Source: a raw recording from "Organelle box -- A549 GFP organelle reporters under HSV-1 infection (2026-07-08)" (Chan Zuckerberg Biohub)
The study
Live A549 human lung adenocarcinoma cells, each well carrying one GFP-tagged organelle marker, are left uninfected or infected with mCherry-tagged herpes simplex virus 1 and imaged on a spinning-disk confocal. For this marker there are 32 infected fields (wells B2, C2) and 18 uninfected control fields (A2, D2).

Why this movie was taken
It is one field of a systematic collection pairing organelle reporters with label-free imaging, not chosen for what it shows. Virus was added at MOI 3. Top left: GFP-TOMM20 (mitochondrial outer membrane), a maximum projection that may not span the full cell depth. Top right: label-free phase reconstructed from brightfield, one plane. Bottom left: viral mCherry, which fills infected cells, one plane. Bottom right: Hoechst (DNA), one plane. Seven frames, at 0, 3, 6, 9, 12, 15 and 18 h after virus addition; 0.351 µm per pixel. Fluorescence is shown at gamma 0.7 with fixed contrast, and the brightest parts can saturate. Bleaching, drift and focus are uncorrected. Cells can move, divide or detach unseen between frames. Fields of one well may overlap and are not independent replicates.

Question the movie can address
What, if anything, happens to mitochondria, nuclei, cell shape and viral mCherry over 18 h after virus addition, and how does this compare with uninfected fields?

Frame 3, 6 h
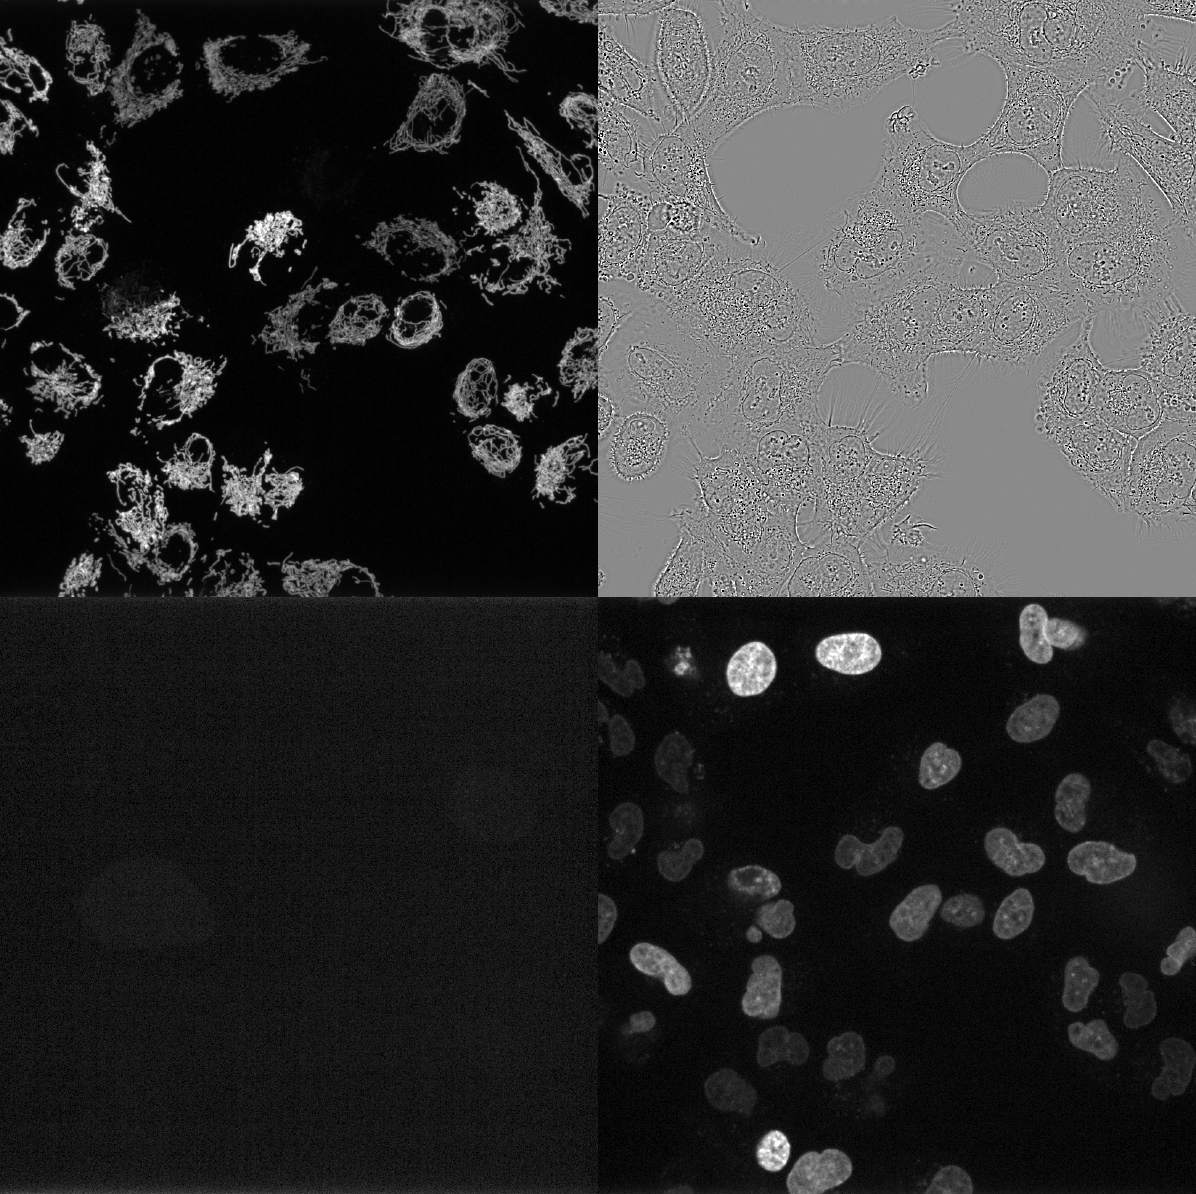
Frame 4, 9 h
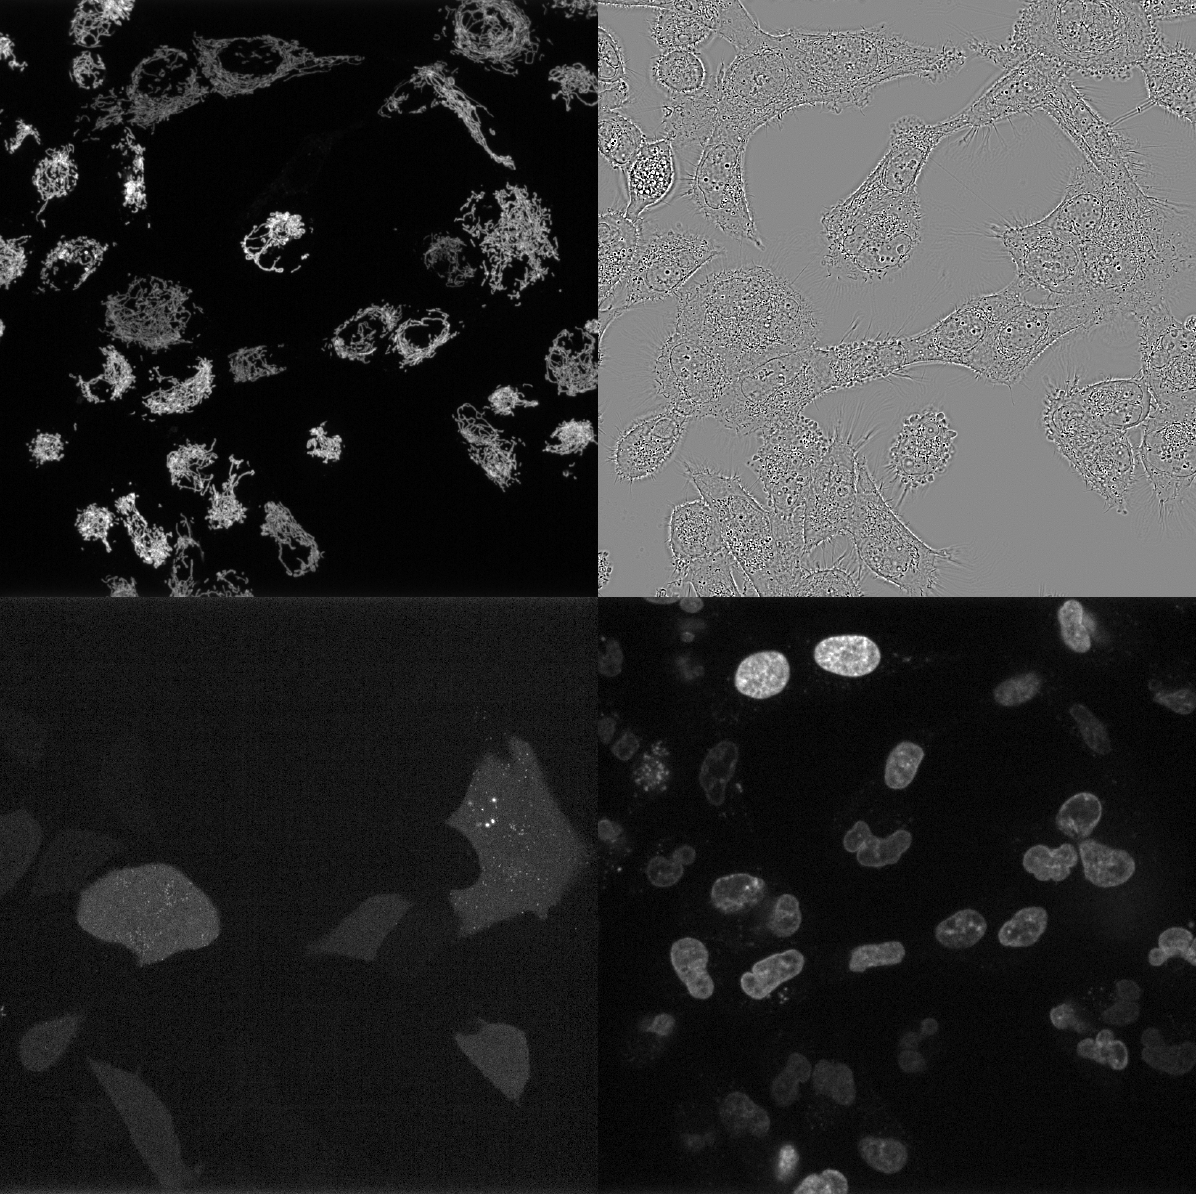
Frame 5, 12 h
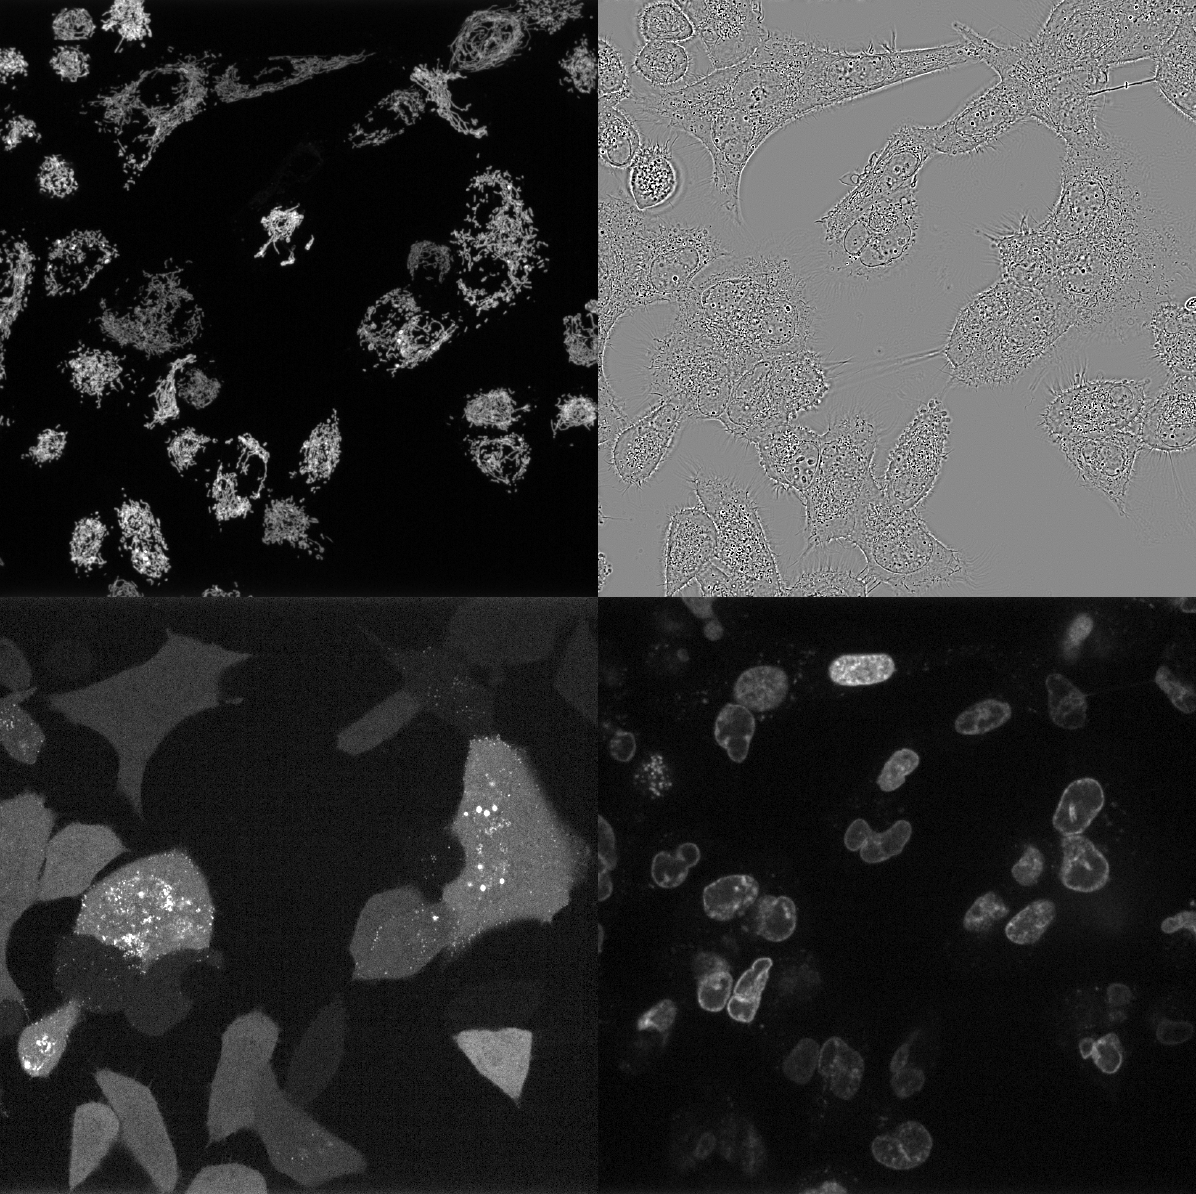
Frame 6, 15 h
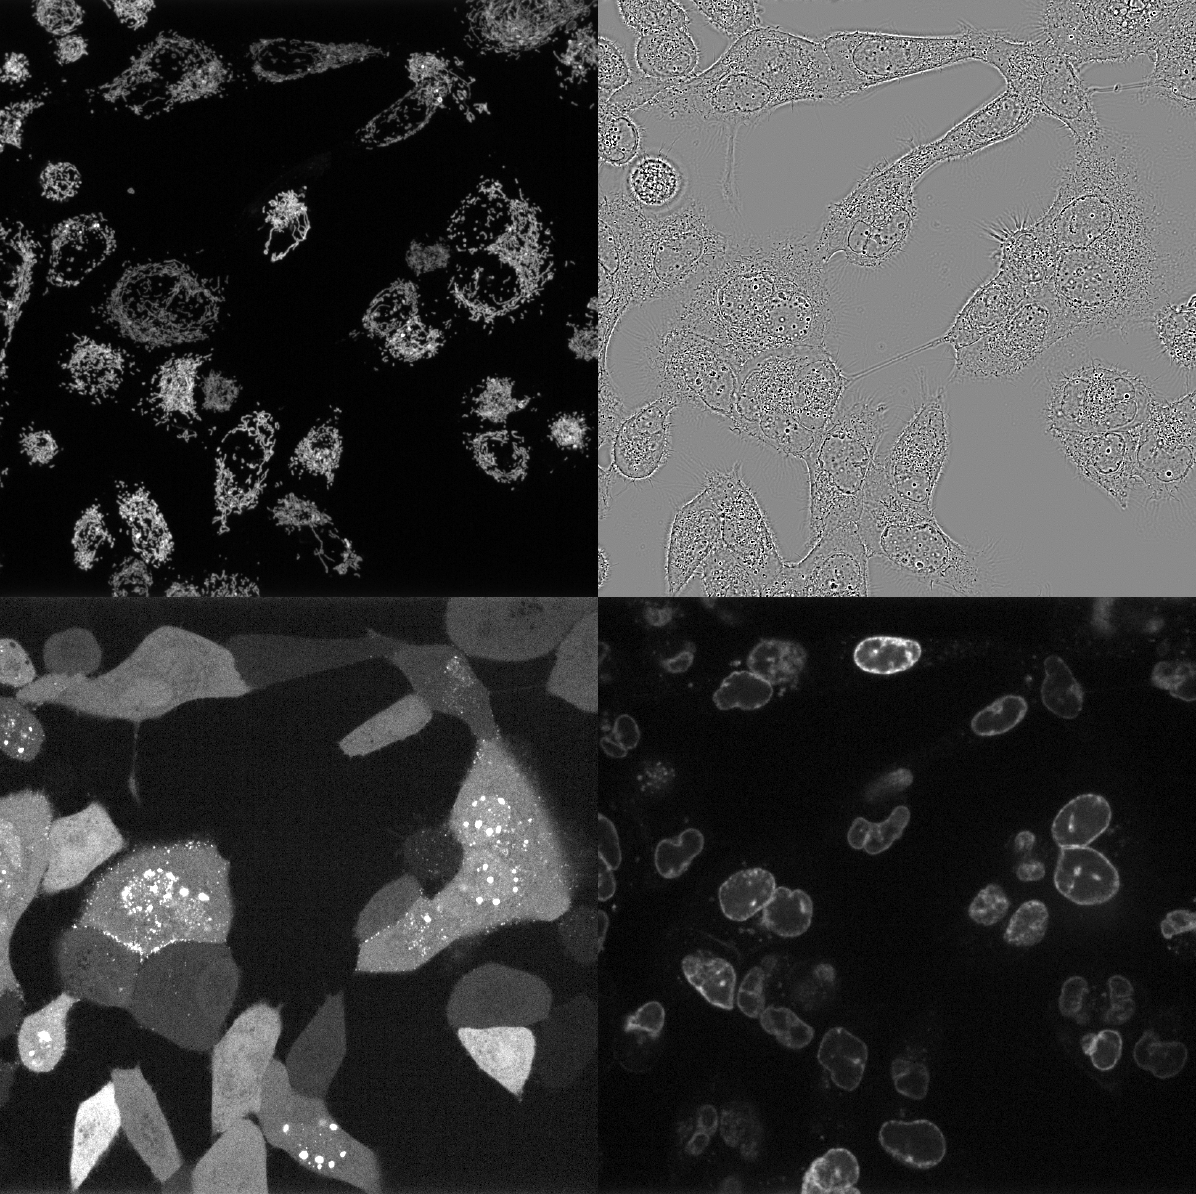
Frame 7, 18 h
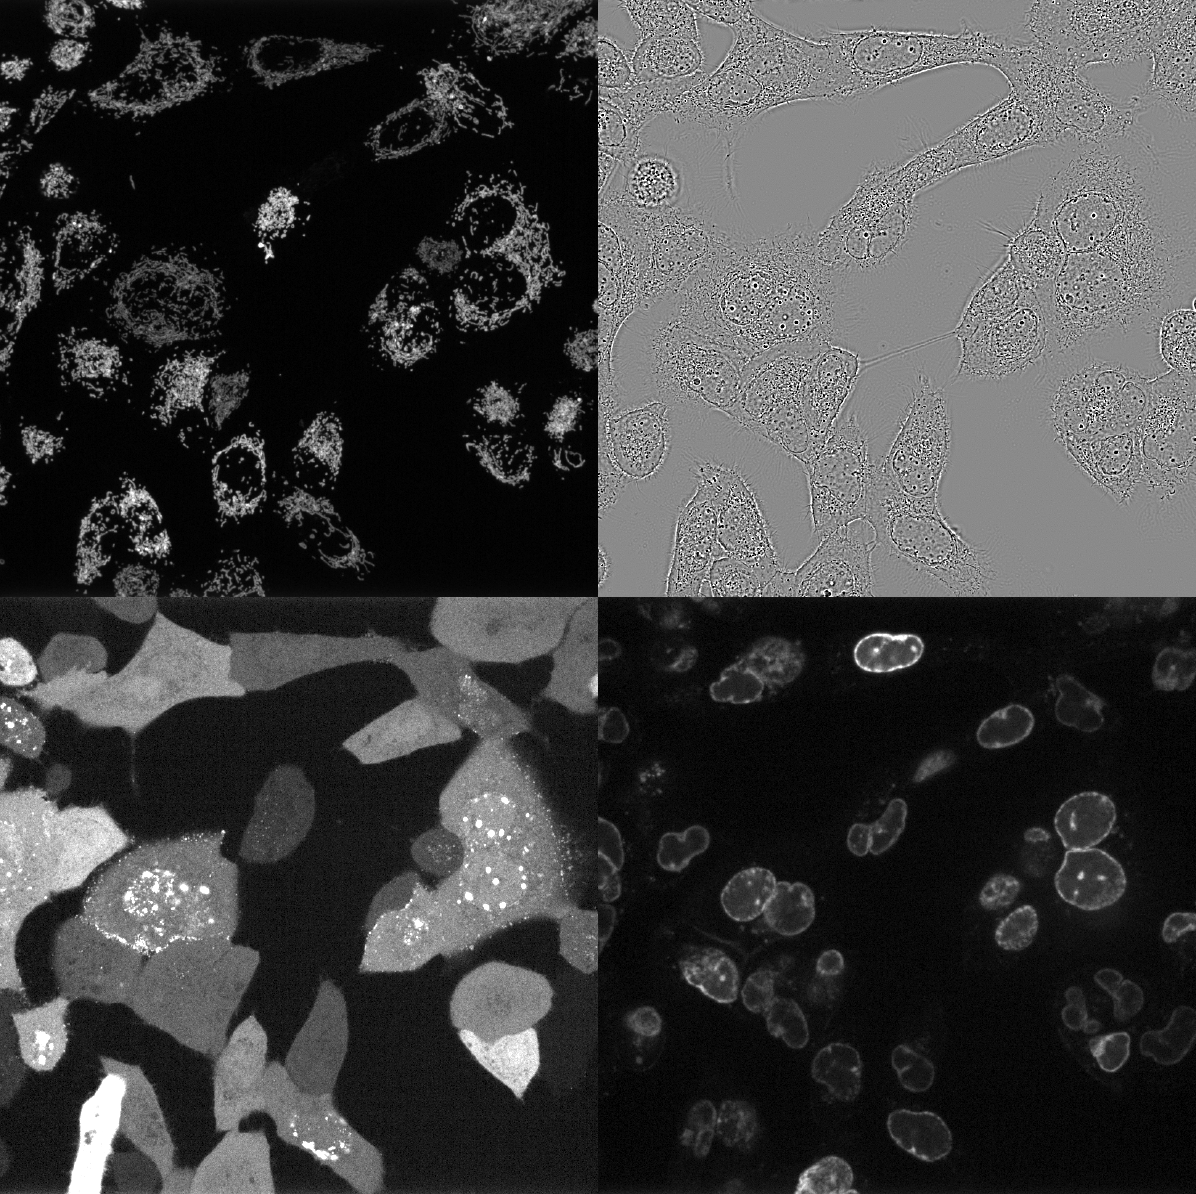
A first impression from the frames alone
Two modes of viral onset: puncta precede diffuse mCherry in cells next to advanced areas, while the earliest cells brighten diffusely first. Seen: the left area, the star-shaped upper-left area and other early cells first appear with even mCherry and few or no bright puncta. At 12 h several cells beside advanced areas instead carry discrete puncta over a barely raised diffuse signal, and their diffuse signal rises by 15-18 h. Known: HSV-1 spreads across cell contacts. Inference: the puncta may be tagged particles received from the neighbour, so the order of signals could separate second-round from primary infection. Alternatives are a thin edge of the bright cell lying over its neighbour, or low-dose primary infection at the same time.

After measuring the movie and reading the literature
Viral specks in a few newly infected cells
At 12 hours a few faintly glowing cells contain small bright viral specks, but only one cell showed specks before its own glow, most cells touching infected neighbours had none, and the specks could be made by the cell itself.

The tests that would decide this finding could not be run: z-stacks, faster imaging, a membrane label and a known mCherry fusion are all missing. The tests that could be run mostly went against it.

HSV-1 often spreads across cell contacts, so a cell beside an advanced infection might contain visible viral particles before making viral protein. The first reader proposed that this order marks second-round infection.

The specks are real. At 12 h three places in the field have discrete mCherry puncta over weak diffuse signal; two uninfected movies are almost free of detections. This channel is a single plane, so no projection or averaging made them, and I undid the display gamma before measuring. A neighbour's thin overlapping edge is still possible for the nearest puncta.

The order is seen in one cell. Of seven cells or groups followed in four infected movies, only the upper-right cell has puncta (two, at 9 h) while its diffuse signal is at the local haze. Elsewhere the two signals appear in the same 3-h frame. The early areas are diffuse-first at 6 h but already have puncta at 9 h, much as later cells do.

Contact does not predict puncta. At 12 h, 5 of 27 dim cells touching a brighter cell have three or more, against 1 of 10 others; a correction made by eye gives 7 of 29 against 0 of 9, p=0.16. One cell touching the right area was diffuse-first. Dim-pixel puncta do lie nearer bright cells in the main field and C_2_0, but come from few cells, and B_2_8 shows no such difference.

A further check reversed my first reading. Puncta counts seemed flat while diffuse rose, as for a delivered load, but the threshold had risen too. At a common threshold puncta increase after 12 h in all seven. That suits assemblies made by the cell itself, as in a B_2_12 cell beside smooth neighbours. It does not exclude received particles gathering into larger spots. The best evidence for transfer is C_2_0, same well, where three segmented regions round one bright cell carry 7-14 puncta at 12 h.

I put cell-made puncta at about 45% and received particles at about 35%. Cause is untested.

No paper accompanies the record. Transfer of fluorescent HSV-1 particles to an uninfected cell, followed about 4 h later by new capsid protein in its nucleus, is published in PMC10883806. Onset order as a marker of infection round is the only new idea, and these four infected movies do not support it.

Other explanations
1. Particles received from the neighbour (first reader; about 35%). For: 1 of 7 puncta-first; the C_2_0 grouping; proximity in main and C_2_0; published precedent. Against: contact does not predict puncta, 5/27 touching versus 1/10 not touching (Fisher p=1.0); my by-eye correction of two cells, made after seeing the pattern, gives 7/29 versus 0/9, p=0.16; 0/6 touching versus 1/18 at 9 h; B_2_8 proximity null (1 in 27.4 kpx near, 1 in 10.8 far) and B_2_12 weak (8 in 24.3, 1 in 7.6); puncta grow rather than stay a fixed delivered load.
2. Overlapping edge or protrusion of the bright cell (about 10%). For: left-below puncta start at 0.8 µm and later lie as a line on the border. Against: upper-right puncta 11-36 µm and C_2_0 puncta 4-26 µm from bright pixels, without the donor's fill. One plane cannot exclude it.
3. Uptake of debris or vesicles carrying mCherry (about 8%): cannot be separated from 1. Some low-signal detections lie at cell edges or off segmented cells.
4. Noise, gamma or projection (about 2%): controls and amplitudes argue against.
Low-dose or late primary infection fits all of these.

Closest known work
Nearest: PMC10883806 (opened by passages). HSV-1 with mRFP-VP26 and gM-pHluorin, live: particles accumulate at cell contacts; a bolus passes to an uninfected cell at about 14 hpi and the recipient shows new nuclear mRFP-VP26 about 4 h later (its Fig. 10B, Movie S4, by the text). Same: particles visible in a neighbour before its own expression, similar hours. Differs: defined tags and transfer followed in time; here A549, 3-h steps, one plane, unknown fusion, transfer unseen. Left as new: only the proposal that onset order identifies the round of infection, which these data do not support.
PMC11915863 (opened by passages): mCherry-VP26 HSV-1 spreading laterally in murine skin, with nuclear assembly sites and cytoplasmic capsids; relevant to cell-made puncta; the passages do not treat signal order.
PMC7948757 (opened by passages): ICP0 / gC-mCherry staging; the tagged late protein localises to compartments from first appearance, so puncta can be stage-dependent.
PMC3432071 (opening only): improperly tagged VP26 aggregates in nuclei.
PMC4810564, PMC9241892 (openings only): superinfection exclusion, background.

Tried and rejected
Rejected on rechecking: I had read flat or falling puncta counts as a fixed delivered load. The detection threshold rises with diffuse signal (upper-right 37 at 9 h to 102 at 18 h), so dim puncta are lost; a common threshold shows growth instead, and the ranking was reversed. A common threshold also adds some diffuse-noise risk at high signal and cannot tell growth from clustering of the same particles.
First watershed merged dim cells and missed the bay cell; a second still missed it and split bright cells, so key cells were boxed by hand. Boxes are approximate as cells move. The contact table includes fragments of single cells and is not independent replicates. Low-signal puncta within 15 µm of bright cells: main 12/16 vs 46% of area and C_2_0 15/19 vs 41% at 12 h, B_2_12 5/6 vs 39%, B_2_8 2/3 vs 47%; at 9 h main 1/4 and C_2_0 1/5, B_2_8 5/6 vs 25%, B_2_12 2/2 vs 9%; many are bright-cell edges, so not used as proof.
Tests needed but not possible here: z-stack position of puncta, faster sampling, membrane label, blocking of cell-free spread, identity of the mCherry fusion, the remaining 28 infected fields. Searches: checks.

